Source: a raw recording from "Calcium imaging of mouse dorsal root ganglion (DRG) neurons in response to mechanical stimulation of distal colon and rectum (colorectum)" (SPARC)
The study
The authors image dorsal root ganglia (DRG, T12 to S1) still connected to the colorectum ex vivo, to characterise how colorectal afferents respond to mechanical and chemical stimuli and where their cell bodies lie.

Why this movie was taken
It is one of many recordings made to survey single-neuron responses across ganglia, mice and stimuli; nobody chose it for what it shows. It films the T12 ganglion of a female mouse, 17.5 weeks, zymosan group (treatment not explained in the record). VGLUT2 sensory neurons express GCaMP6f (brighter when calcium rises); widefield. The stimulus, read from the file name, is probably graded colorectal distension (steps from 15 to 60 mmHg); onset times are not recorded. Only a small share of a ganglion's neurons serve the colon. Top: fluorescence as deposited, reduced in size. Bottom: same field, aligned, each spot's rise over its baseline relative to its surroundings (black none, white 4%), lightly smoothed; whole-field changes are hidden, and focus shifts, movement or debris can light it up. Rings or crescents during shifts are probably dust. 175 frames, about 35 s (timed from this mouse's other recordings); one frame in 12 kept, so brief events can be missed. Scale unknown.

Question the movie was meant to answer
Do any neurons in this ganglion change calcium during the recording, and if so which, when and for how long?

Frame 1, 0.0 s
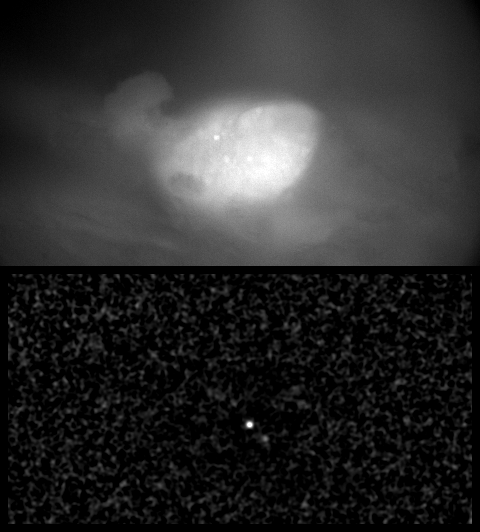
The T12 dorsal root ganglion is a compact cluster of sensory cell bodies, here the bright oval body brought up by GCaMP6f in its VGLUT2 neurons, with dimmer tissue, probably nerve root or connective tissue, attached at one end. Each neuron sends one axon branch to a peripheral target and another to the spinal cord; the few serving the colorectum have endings in its wall. Stretch opens mechanically gated channels there, and the resulting spikes can invade the soma and open voltage-gated calcium channels, so GCaMP6f brightens within a fraction of a second and fades more slowly as calcium is cleared. Probable stepwise distension will test which somata are driven this way.

Most of the ganglion is quiet, its glow being resting indicator from many overlapping, out-of-focus somata. One small, soma-like spot near the middle, however, already stands at or above the 4% ceiling over its baseline, and a fainter neighbour is slightly raised. The first is probably a neuron with elevated calcium, from ongoing firing or an event before recording began; one frame cannot say which, or tie it to the colon. The brightest spot in the raw fluorescence shows no rise, so its brightness is steady, perhaps from high indicator expression, an unhealthy calcium-loaded cell or autofluorescence.

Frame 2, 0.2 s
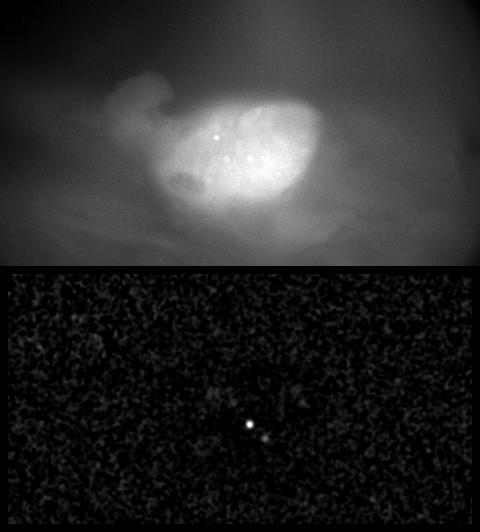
The same two neurons stay raised and no other soma clearly joins them, so the ganglion's state has not visibly changed. The strongly raised spot coincides with a small bright cell in the raw fluorescence and, like its fainter neighbour, keeps its place and size. That repeat makes both unlikely to be single-frame noise and favours real, soma-sized sources.

It does not yet separate continuing firing from the slow tail of an earlier burst. Somatic calcium is cleared by pumps, exchangers and mitochondria, and after a burst it can take longer than 0.2 s to fall noticeably; the stronger cell is also at the display ceiling, so a modest decline would be hidden. The neighbour sits below that ceiling and looks about as bright as before, so its calcium is probably steady over this interval. Very faint patches elsewhere in the ganglion are too close to the background flicker to count as responses.

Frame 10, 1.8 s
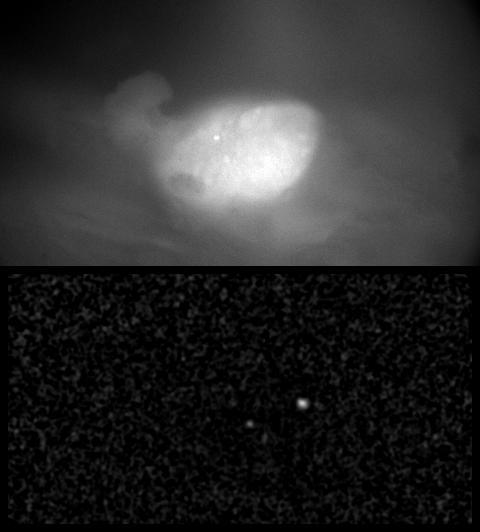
A third neuron is now taking up calcium while the first two begin to recover. The new one lies near the ganglion's edge, at the end away from the attached root-like tissue. It was already slightly raised at 0.2 s, is clear by 0.8 s and keeps brightening to 1.8 s. A single spike would give a quick jump and then decay, so this climb of more than a second probably reflects a train of spikes, each adding calcium faster than it is cleared.

The first neuron falls steadily from the ceiling to about a third of its initial rise, and its small cell body also dims in the raw fluorescence. Its neighbour falls only to about half. Both declines favour the tail of earlier bursts over sustained firing at the same rate. The ganglion's outline and its brightest spot stay put, which argues against a focus shift.

The staggered timing could mean different distension thresholds or spontaneous firing; without onset times, neither can be chosen.

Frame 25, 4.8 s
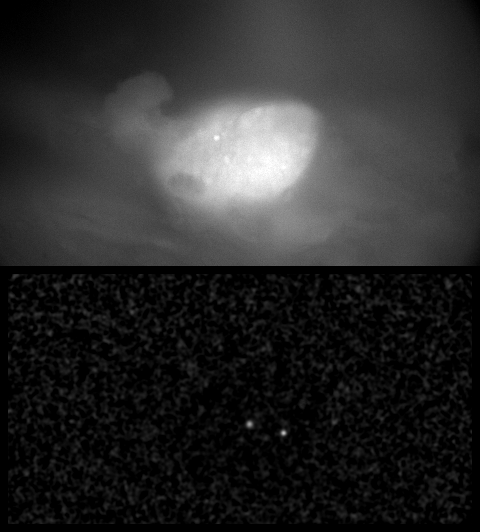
Individual sensory neurons are taking brief turns with raised calcium, and one has started again. The neuron near the ganglion's edge peaks at about 2.2 s, stays high until about 3.4 s, then loses most of its rise by 4.8 s. Its episode has lasted more than four seconds, probably a spike train that stopped, after which calcium was cleared.

A fourth neuron, lying between that cell and the ganglion's nearer margin, is silent at 3.2 s but clearly raised at 3.8 s and still up at 4.8 s. Its step within 0.6 s suggests a faster burst onset than the edge cell's slow climb.

The first neuron falls to about a fifth of its initial rise by 2.4-2.8 s without reaching rest, peaks again near 3.4 s, dips, and by 4.8 s is back to about half. Its earlier fall was therefore a pause, not lasting recovery; it probably fires in intermittent bursts. Its faint neighbour has stopped falling steadily and stays weakly raised throughout, at roughly a third to a half or more of its starting level, so it is still partly loaded with calcium.

Such unsynchronised, recurring activity fits cell-specific firing better than one shared distension step, though different thresholds remain possible.

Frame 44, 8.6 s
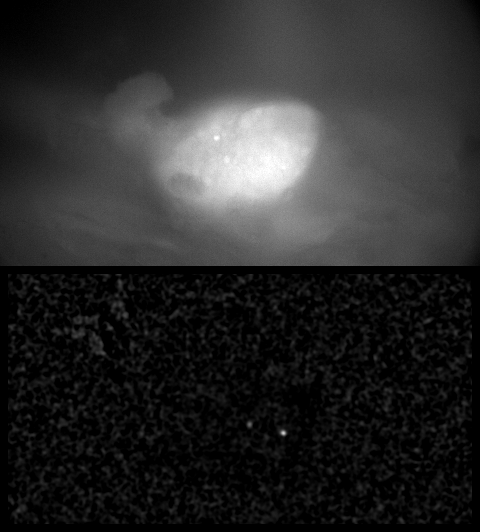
Sensory neurons now behave differently: one holds its calcium high while another goes through repeated transients. The fourth neuron stays clearly raised from 4.8 to 8.6 s with no obvious decay, making its episode about five seconds long so far. Clearance should have lowered calcium had entry stopped, so continued spiking probably balances pumping, although impaired calcium handling could also hold a plateau. A slowly adapting afferent could fire like this through a held stretch, but T12 lies in the splanchnic pathway, where muscular afferents are uncommon and adapt faster than pelvic ones (PMC6288476). Without an onset time, this could equally be spontaneous.

The first neuron climbs to a peak around 5.6 s, falls to about a third of that by 7.8 s, then rebounds to about half at 8.2 s before easing again. These repeated partial recoveries support intermittent bursting. Its neighbour stays weakly raised, strengthening slightly from about 6.2 to 8.2 s, so it too is still active or slow to clear. The edge neuron, its decay complete by about 7 s, is quiet, and no new soma clearly joins. Irregular patches beside the root-like tissue come and go outside the ganglion, more like movement or debris than neurons.

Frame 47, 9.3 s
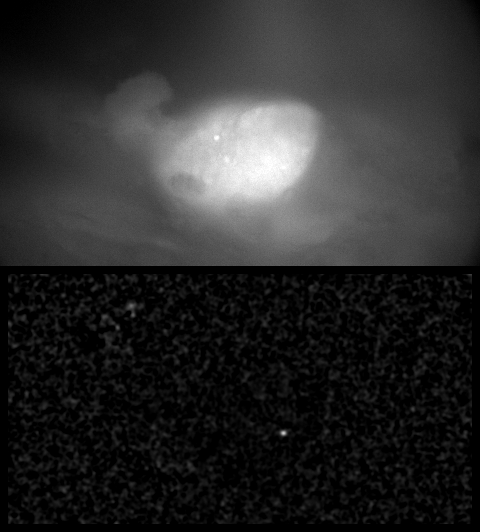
The fourth neuron is still holding its calcium high and is now the only soma strongly raised in the ganglion. Its signal shows no convincing decline through 9.3 s, so the episode has lasted almost six seconds. The edge neuron, by contrast, went from peak to rest in about four seconds. If the fourth cell clears calcium at a similar rate, entry must be continuing, probably through sustained spiking, although slow clearance in this one cell remains possible.

The first neuron is fading: at 9.3 s it keeps less than half of its 8.6 s level, a small residue that is hard to see but not yet gone. Its neighbour also declines and is about as faint. Both look like recovery after their last activity, with pumps and exchangers lowering calcium. A small change in focus could hide such weak signals, but the fourth neuron's steadiness makes a large one unlikely.

The patches beside the root-like tissue vanish and reappear in a different place within 0.2 s, which further supports movement or debris rather than neuronal calcium.

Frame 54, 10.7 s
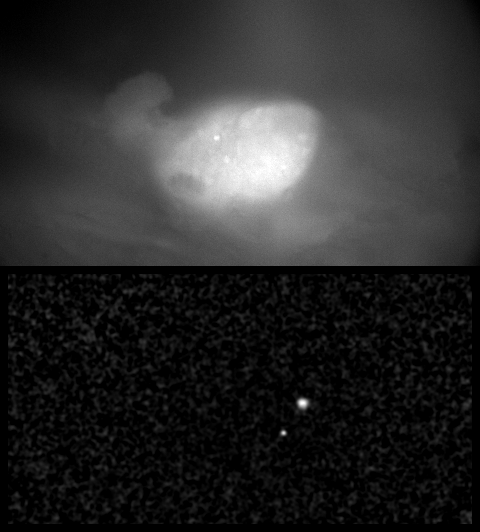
A sensory neuron near the ganglion's edge, at the end away from the root-like tissue, is now loading calcium in a second, sustained climb. It leaves background at about 9.4 s, is clear by 9.9 s, and is close to the display ceiling by 10.7 s. Its signal is centred on the same soma as the edge neuron's first episode, so this is almost certainly the same cell firing again. A rise lasting about a second again suggests a spike train, with calcium entry outpacing clearance. Its wider signal may reflect a larger soma or one slightly out of focus.

The fourth neuron holds its plateau, now about seven seconds long, and does not change as the edge cell rises. That independence argues against a shared focus or movement effect. The repeat makes recurrent bursting a good candidate, but a new distension step or colonic contraction could also recruit the cell.

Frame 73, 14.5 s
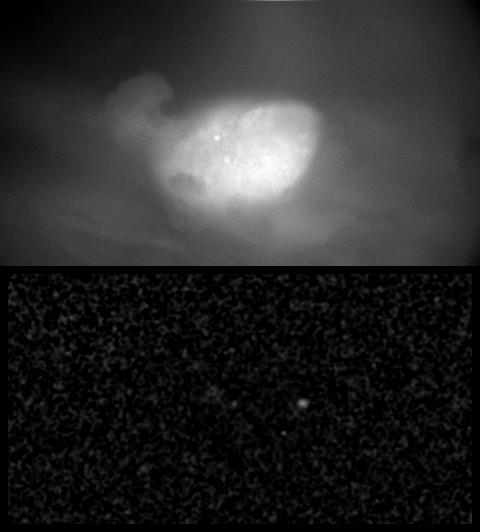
Both active sensory neurons are now recovering, as calcium clearance overtakes entry. The fourth neuron holds its plateau until about 12.7 s, some nine seconds after onset, then fades to about a third of it by 14.5 s. A drop this fast makes slow clearance a poor explanation for the plateau and supports continued calcium entry, probably from sustained spiking that has now slowed or stopped. The edge neuron stays near the display ceiling until about 12.7 s, remains strong at 13.3 s, and falls to less than half by 14.5 s.

Although they started seconds apart, the two decline almost together, which could mean a shared drive ended, such as distension being released, or could be coincidence.

Two broad, faint patches also appear inside the ganglion. One, beside and partly overlapping the first neuron, rises quickly at about 12.3 s, is clearest from 12.3 to 13.1 s and then fades; it is wider than that neuron's own sharp signal, so it is probably a deeper cell next to it. The other, near the steadily bright spot, builds from about 11 s and is strongest at 13.9 s. Slight tissue movement remains possible for such weak signals. A tiny spot at 14.5 s is too new to call.

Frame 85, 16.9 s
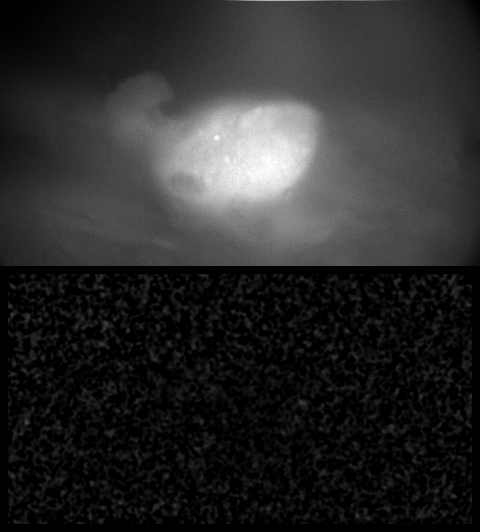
The ganglion is returning to rest, after the edge neuron briefly interrupted its own recovery. Its calcium stops falling at about 14.7 s, rises again to a small peak at 15.3-15.5 s, then drops to a faint residue by 16.5 s that flickers slightly at 16.9 s. Renewed spiking probably offset clearance for about a second before stopping. The episode has lasted more than seven seconds.

The fourth neuron keeps fading throughout and is close to rest by about 15.7 s. It did not rally with the edge cell, so although the two began declining together, the edge cell must have received or generated some further drive of its own.

The tiny spot near the middle strengthens at 14.9 s and has mostly faded by 16.1 s, so it may be a small neuron with a transient of about two seconds. The broad patch by the steadily bright spot stays in place, is clearest around 15.3 s and then weakens, which favours a deeper, out-of-focus neuron over passing debris. Its weakening alongside the edge cell could reflect a common input, coincidence or a slight focus change.

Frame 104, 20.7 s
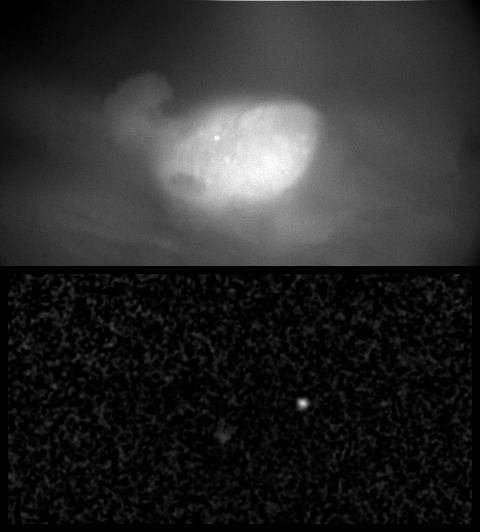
The sharply outlined neurons stay quiet for about two seconds, then a sensory neuron near the edge away from the root-like tissue starts loading calcium again. It is centred on the edge neuron's soma, so it is almost certainly the same cell. It is at background from 17.5 to 19.3 s, visible by 19.7 s and strongly raised by 20.7 s, again suggesting a spike train. It is this cell's third episode, with rises starting near 0.4, 9.4 and 19.6 s. That roughly ten-second spacing fits recurrent bursting. Repeated colonic contractions or distension steps could also produce it, although a published mouse protocol with this pressure range held each step for 5 s (PMC6513768), which would not by itself give ten-second gaps.

A broad, faint patch mid-ganglion, on the root-like side of the first neuron, emerges from about 19.9 s and is clearer at 20.7 s. It may be a deeper neuron receiving the same drive, but one near-coincident onset is weak evidence. The earlier patch by the steadily bright spot lingers faintly until about 18.7 s, so its fading did not closely match the edge cell's.

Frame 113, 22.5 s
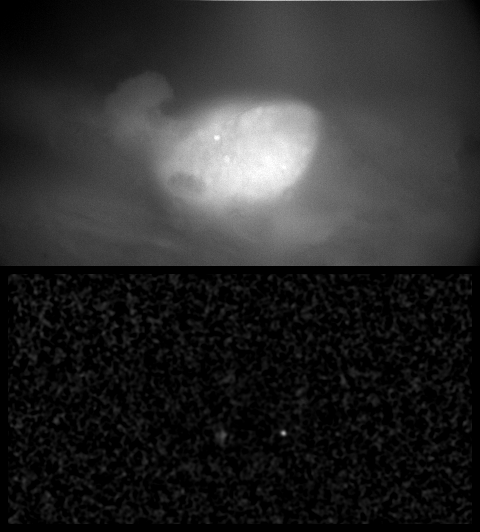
Activity in the ganglion passes from one sensory neuron to another: the edge neuron clears its calcium while a smaller soma, farther inside the ganglion, loads. The edge neuron holds its peak until about 20.9 s, falls to about half by 21.5 s, stays there with a slight rebound to 22.1 s, and is near background by 22.5 s. The pause suggests some further spiking before it stopped. This third episode lasted about three seconds, against more than four and more than seven before. Onsets are similarly spaced but durations are not, so its spike trains probably vary in length.

The smaller soma starts at about 21.1 s, is strong by 21.7 s, peaks near 21.9 s and is still raised at 22.5 s. It is centred on the fourth neuron's soma and is equally compact, so it is almost certainly that cell firing again. Its rise during the edge cell's fall argues against a simple shared focus change.

The broad mid-ganglion patch fluctuates but outlasts the edge cell's transient, weakening my suggestion that the two receive the same drive.

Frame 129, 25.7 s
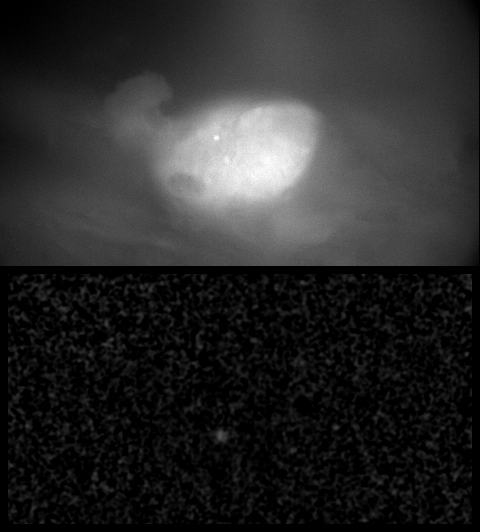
The fourth neuron finishes its transient, leaving the broad mid-ganglion patch as the only clear signal. The fourth neuron's calcium is still about two-thirds of peak at 23.1 s, about half by 23.5-23.7 s, and a faint trace by 24.7-25.3 s. The whole episode lasted about four seconds, so this probably reflects a short spike train followed by pump and exchanger clearance. It did not repeat its earlier plateau of some nine seconds, so its firing varies in duration.

The broad patch stays in place with small fluctuations, now over five seconds after it appeared, and is slightly stronger at 25.7 s. Its persistence favours a deeper, out-of-focus neuron with sustained calcium entry or slow clearance. A slight shift of the tissue from about 25 s leaves a movement contribution possible, especially to the late brightening. The edge neuron shows only a faint flicker near 23.3 s and is then silent, so the patch's activity does not depend on the edge neuron's bursts.

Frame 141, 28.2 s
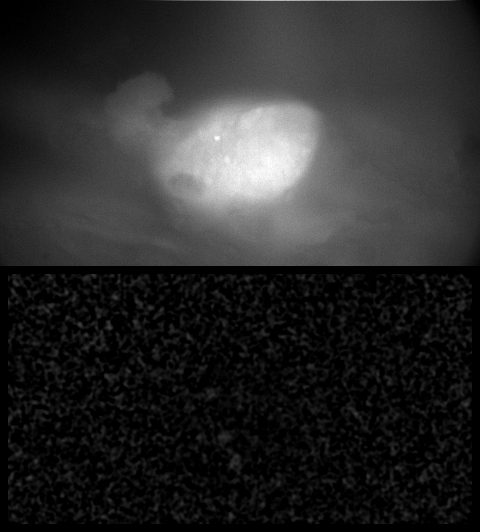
The deeper mid-ganglion source stays active for most of this interval, then weakens, so this probable neuron may be starting to clear its calcium about eight seconds after its first signs. Its broad patch dips at 26.1 s, recovers by 26.6 s, weakens around 27.4 s, is clear again at 27.8 s and is only faint at 28.2 s. Because earlier dips reversed within half a second, one low frame cannot establish recovery. The fluctuations could reflect uneven spiking, but they are also small enough for noise or movement; the ganglion jitters slightly until about 27.4 s and then settles.

A second, fainter patch builds gradually beside it, toward the ganglion's margin. It is barely detectable at 25.7 s, clear by about 26.6 s and still in place at 28.2 s. It outlasts the jitter, which favours another out-of-focus neuron with slightly raised calcium, though movement may have contributed to its first appearance. The edge neuron stays low until the very last frame and the small soma near it keeps only a fading trace, so neither shows a clear new burst here.

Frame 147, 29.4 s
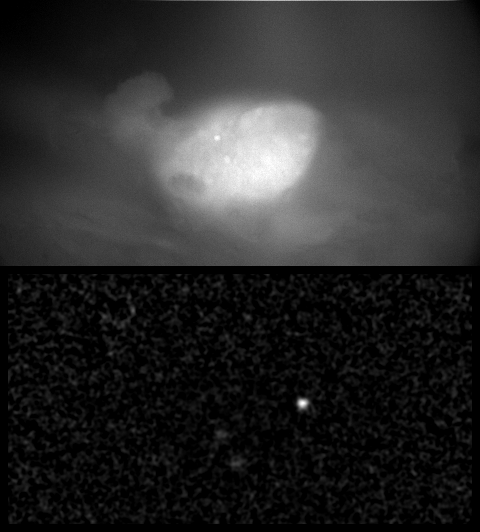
A sensory neuron near the ganglion's edge, at the end away from the root-like tissue, is loading calcium again. It begins to rise at about 28.2 s, is visible at 28.4 s, and climbs through each frame to about the display ceiling by 29.2-29.4 s. A rise lasting about a second again suggests repeated spikes adding calcium faster than it is cleared. It is centred on the edge neuron's soma, so that cell's onsets now fall near 0.4, 9.4, 19.6 and 28.2 s. These roughly nine-to-ten-second gaps strengthen the case for recurrent bursting, but intrinsic rhythm and repeated colonic contraction or distension remain indistinguishable.

The two broad mid-ganglion patches stay in place: the first is barely visible until 28.8 s and partly regains strength from 29.0 s, while its neighbour also persists. So the weakening at 28.2 s was not lasting recovery. Both patches preceded this burst, so the edge cell did not trigger them; focus changes could still affect such weak signals.

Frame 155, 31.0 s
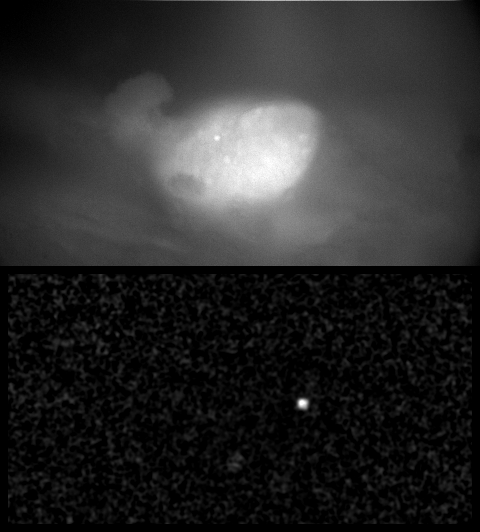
The edge neuron is holding its calcium high, so entry now roughly keeps pace with clearance, probably through continued spiking. Its soma stays near the display ceiling from 29.4 to 31.0 s and coincides with a small bright cell body in the raw fluorescence. The episode has lasted about 2.8 s. In its third episode this cell was already falling within half a second or so of its peak, so this spike train is probably longer, though a modest decline would be hidden at the ceiling. The varying length suggests that whatever starts its bursts does not fix when they end.

The deeper source on the root-like side of the first neuron fades into background by about 30.2 s and stays low. The tissue lies still and equally sharp over this time, so this looks like real recovery after about ten seconds. Its neighbour nearer the margin persists, so the two are probably separate neurons. The fourth neuron stays quiet.

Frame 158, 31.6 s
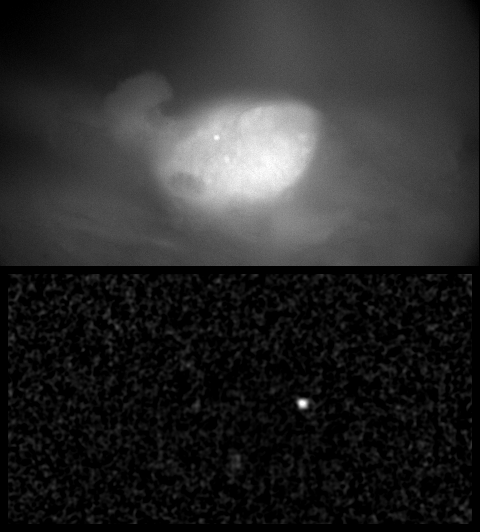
The edge neuron keeps its calcium high, so the ganglion's state has not visibly changed. Its soma stays near the display ceiling in every frame to 31.6 s, stretching this fourth episode to about 3.4 s. That already exceeds the whole third episode, in which the cell had fallen to half about two seconds after onset. Spiking is therefore probably still supplying calcium about as fast as pumps and exchangers remove it, although a slow decline could be hidden at the ceiling.

The faint source toward the ganglion's margin also persists in place, with no clear trend. The deeper source on the root-like side of the first neuron stays silent, even though the ganglion shifts slightly at about 31.4 s; that steadiness favours real calcium recovery in this cell. No other soma clearly joins, so the edge cell's sustained activity is not accompanied by visible recruitment of its neighbours.

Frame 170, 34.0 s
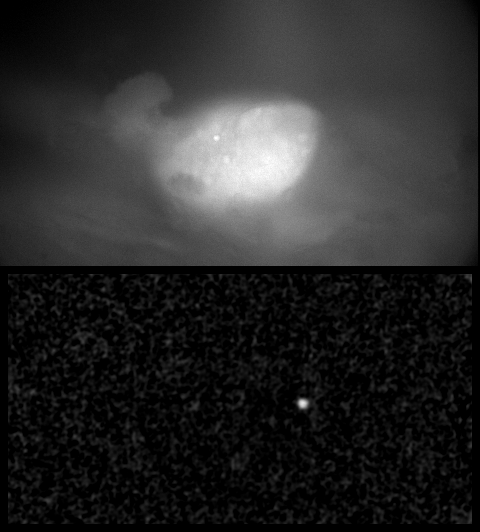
The edge neuron is still holding its calcium high, now about 5.8 s after onset, and may be starting to recover. Its soma stays near the display ceiling until about 33.0 s, then sags by roughly a tenth over the next second. The decline runs through several successive frames, so it is probably real, and would mean that spiking has slowed a little and clearance is beginning to win. In its third episode this cell fell to half within a second of its peak, so its clearance can be fast and continued calcium entry best explains the long plateau. This episode is approaching the length of the second, nearly eight seconds, so the cell's bursts start at fairly regular intervals but vary widely in duration.

The faint source toward the ganglion's margin dips after about 32.8 s but is still above background at 34.0 s, so this probable deeper neuron has not clearly recovered. The fourth neuron and the first remain quiet. Weak outlines that light up toward the root-like end follow the tissue's slight shift and are more likely movement than new neurons.

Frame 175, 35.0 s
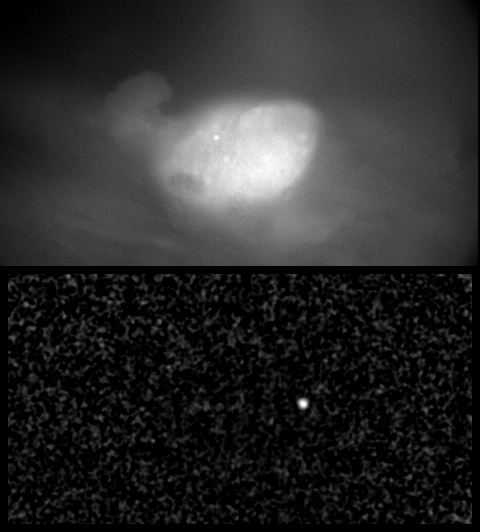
The edge neuron is still holding its calcium high as the recording ends, about 6.8 s after onset. Its soma stays slightly below its earlier plateau until about 34.6 s and brightens again by 35.0 s, so the sag was not the start of lasting recovery. Continued spiking probably still balances clearance. The episode is nearly as long as the second, just under eight seconds, but its end goes unrecorded.

The source toward the ganglion's margin keeps a faint signal to the end, although background flicker is stronger at 35.0 s, so its recovery is not seen. No new soma clearly joins.

Over 35 s, then, a few neurons changed calcium: the edge cell four times, the fourth twice, the first in repeated transients, plus some weaker sources. In another recording of this ganglion at closely matching focus, made with fluid flow along the colorectal lining, the edge and first neurons stay quiet throughout, so their firing here is not constant. Their unsynchronised timing still favours cell-specific firing over one shared distension response, but without onset times neither a stimulus response nor a colonic origin can be established.

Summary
The T12 ganglion holds sensory cell bodies whose peripheral axons reach body tissues, a few of them in the colorectum. Spikes that invade a soma open calcium channels and brighten GCaMP6f; pumps, exchangers and mitochondria then clear the calcium. Most of the ganglion stayed quiet while a few neurons were active in turn.

The first neuron was already raised at 0 s, fell to about a fifth by 2.4-2.8 s, peaked again near 3.4, 5.6 and 8.2 s, and faded to near rest by about 10 s. Its fainter neighbour halved within 2 s, stayed weakly raised to about 8.2 s and then faded. The edge neuron had four episodes: about 0.4-5, 9.4-17, 19.6-22.6 and 28.2 s to the end; it was already slightly raised at 0 s, and after the first its soma went on dimming to about 6.5 s. The fourth neuron rose at about 3.4 s, held a plateau to about 12.7 s and neared rest by 15.7 s; it was active again at about 21.1-25 s. Broader, fainter sources came and went, probably deeper neurons. Rises of about a second and long plateaus followed by faster recovery suggest spike trains rather than single spikes.

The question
Yes, some neurons changed calcium: three clear somata (edge, first, fourth), with episodes of roughly 3 to 12 s. The first neuron's faint neighbour is a weaker but lasting fourth. Less certain are a tiny spot (about 14-16.5 s) and broad patches: one beside the first neuron (12.3-13.5 s), one by the steadily bright spot (about 11-19 s), one mid-ganglion (about 19.9-30.2 s) and one near the margin (about 25.5 s to the end). The mid-ganglion source is also active at the same place in another recording, which supports a real cell.

The movie answers this partly. Which cells and roughly when is clear: the first neuron at 0.0 s, the fourth at 8.6 s, and the edge cell at 20.7, 29.4 and 35.0 s. Repeats are centred on the same somata, so identity is fairly secure. The first event's start and the last one's end are unrecorded, brief events may be missed, and the display ceiling hides peaks. Nothing here ties any change to distension or the colon. In a recording of this ganglion at closely matching focus with mucosal flow, the edge and first neurons stay quiet, so they are not active all the time; that fits a distension effect or activity that comes and goes.

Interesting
1. The edge neuron's onsets are about 9, 10 and 8.6 s apart, but its episodes last about 3 to nearly 8 s. An internal rhythm or repeated colonic contractions could start them. Steps of 5 s, as in a published protocol with this pressure range (PMC6513768), do not match the gaps on their own, nor do colonic motor complexes, which last about 20 s in isolated mouse colon (PMC7418536). Recurrence is fairly sure; a rhythm from four onsets is tentative, and the cell's silence in the flow recording speaks against a constant one. Record for minutes with colonic pressure, then block conduction in the peripheral nerve: an internal rhythm arising in the soma should persist, whereas activity from an inflamed paw stopped with such a block in mouse L4 ganglia (PMC11017743).

2. The fourth neuron held calcium for about nine seconds, then cleared over about three. This suggests sustained spiking that stopped. A slowly adapting afferent would do this, but in the splanchnic pathway that T12 serves, muscular afferents are uncommon and adapt faster than pelvic ones (PMC6288476). I am moderately sure of continued entry, unsure of its cause. Record spikes alongside calcium, and repeat timed distensions.

3. Active neurons did not visibly recruit neighbours, even during the edge cell's long bursts. In other work, colitis increases gap-junction coupling among satellite glia, and between some neurons, in mouse ganglia (PMC4602093); I see no sign of spreading activity here, but one short movie is weak evidence. Compare co-activation in zymosan and control ganglia, with and without gap-junction blockers.

